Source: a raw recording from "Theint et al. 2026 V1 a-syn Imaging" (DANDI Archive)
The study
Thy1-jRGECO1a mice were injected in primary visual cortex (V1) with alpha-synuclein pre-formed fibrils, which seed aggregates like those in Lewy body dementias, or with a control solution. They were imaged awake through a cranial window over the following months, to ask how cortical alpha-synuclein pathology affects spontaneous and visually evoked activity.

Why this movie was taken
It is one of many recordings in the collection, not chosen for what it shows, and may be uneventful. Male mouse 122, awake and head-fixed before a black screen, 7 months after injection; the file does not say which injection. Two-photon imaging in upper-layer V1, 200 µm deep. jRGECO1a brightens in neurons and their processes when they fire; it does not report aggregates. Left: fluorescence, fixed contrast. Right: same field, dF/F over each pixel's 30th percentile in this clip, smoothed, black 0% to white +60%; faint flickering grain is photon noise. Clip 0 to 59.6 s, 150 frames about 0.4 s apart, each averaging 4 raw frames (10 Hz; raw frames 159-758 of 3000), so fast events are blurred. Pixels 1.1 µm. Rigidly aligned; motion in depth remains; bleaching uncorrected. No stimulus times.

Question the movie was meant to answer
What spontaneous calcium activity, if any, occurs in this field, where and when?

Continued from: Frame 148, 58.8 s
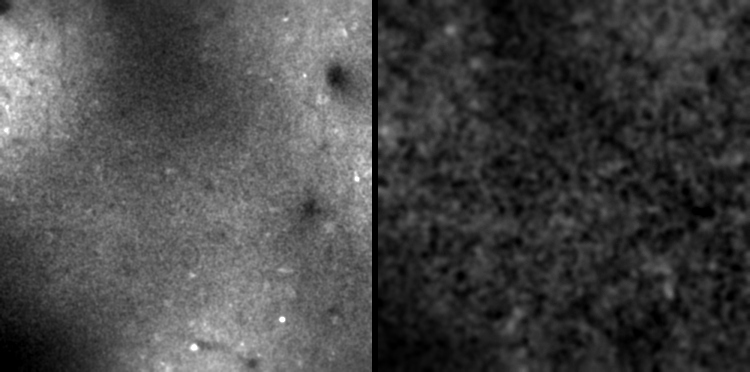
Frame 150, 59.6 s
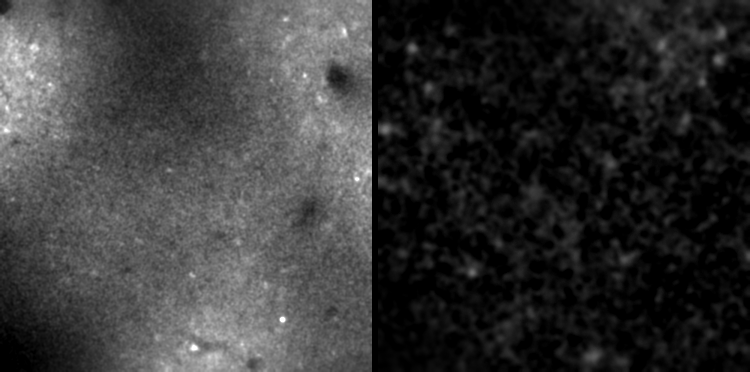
The network holds its shared activity for one more moment, then loses about two thirds of it, leaving weak calcium over most of the field. At 59.2 s the neuropil is still broadly raised, most at upper right, so drive probably still reaches many dendrites and axons. By 59.6 s a faint rise remains in many places and is strongest at upper right. Clearance from jRGECO1a can account for a fall of this size in 0.4 s, although several puncta change too, so a small depth movement may add to it.

Three upper-right spots appear by 59.2 s and keep their sites as the neuropil drops. They may be somata or dendrites whose transients outlast the shared signal, but the brightest borders the large vessel, where a tissue shift could mimic firing. Two upper-left spots at 59.6 s match newly clear raw puncta. One lies where a spot lit at 0.4 to 0.8 s and may be firing again; movement into focus is the alternative.

The clip therefore ends with irregular, field-wide fluctuations and sparse local transients as its main pattern.

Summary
In upper-layer V1, firing admits calcium that brightens jRGECO1a. Local spots probably report somata or thick dendrites, and the clearest are about 11 µm across, the size of a cell body; neuropil pools many dendrites and axons. Over the minute, neuropil calcium fluctuated irregularly and largely together across the field, while sparse, changing sets of spots lit briefly. Broad rises came near 0.0 to 0.4, 2.4, 4.4, 6.0 to 6.8, 9.6 to 10.8, 14.4 to 15.6, 20.0 to 20.4, 22.0, 25.2 to 25.6, 38.4 to 40.4, 45.6, 52.0 and 58.8 to 59.2 s. Near-silent phases included 5.2, 8.0, 12.8, 26.8 to 27.2, 29.6 to 30.0, 32.8, 40.8 to 41.2, 48.8 to 49.2, 54.4 and 56.4 s. These suggest shared drive waxing and waning, perhaps with recurrent activity or arousal. The fastest falls, such as 4.8, 12.8, 20.8 and 40.8 s, remove 60% or more of the signal in 0.4 s, which fits jRGECO1a half-decays of 110 to 390 ms in mouse V1 (PMC6181368, PMC4846379). Steady puncta do not dim with them, and landmarks do not change more than usual overall, so movement is not needed to explain the pattern, though it may sharpen some steps, notably 53.6 s. The suggested two-second rhythm did not hold. Both the field and steady puncta dim by about a tenth from the first to the last third, so part of the late decline is probably bleaching or slow drift.

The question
Largely answered for this clip. Spontaneous activity occurs as field-wide neuropil fluctuations and brief local transients that rise within a frame or two and mostly fade within about a second. Sudden local brightenings vastly outnumber equal local dimmings. The best local evidence is the left-side cell at 17.6 to 18.4 and again at 22.4 s, the lower-right corner cell at 6.4, 10.8, 12.0 and 14.4 s, the right-edge cell at 6.4 and 20.4 s, and a lower-field cell at 25.6, 30.8 and 40.4 s. Upper-left spots recur, notably at 2.4, 35.6 to 36.8, 44.4 and 52.4 to 52.8 s. Movement in depth cannot be fully excluded, and 0.4 s averaging blurs bursts, so counts and amplitudes stay approximate. Other spontaneous recordings from this mouse and others show similar abrupt swings, but none is an identified control. Nothing here can be attributed to alpha-synuclein, since the injection is unknown.

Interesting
First, the same sites light again and again: about twenty are active three or more times, against two or three expected if events fell at random places. One upper-left site is active at 0.0, 20.0, 36.8 and 44.4 s. A minority of neurons may carry much of this activity. Confidence is moderate, because some sites hold puncta that move through focus. Volumetric imaging with a calcium-independent structural marker would test this.

Second, some cells light while neuropil is low, as at 36.4 and 45.2 s, whereas the recurring lower-field cell fires only when neuropil is raised. Cells may differ in how tightly they follow shared input. Confidence is moderate for the dissociation, low for its cause. Cell-attached recording, or separate axonal and somatic indicators, could test it.

Third, some raw puncta stay bright throughout, including one in the lower field, while neuropil rises and falls. They may be lysosomal indicator, which is known for jRGECO1a (PMC4846379), or lipofuscin. Persistence is clear, identity uncertain. LAMP1 staining and spectral imaging, including uninjected and indicator-negative mice, would distinguish these and show whether their number changes with pathology.

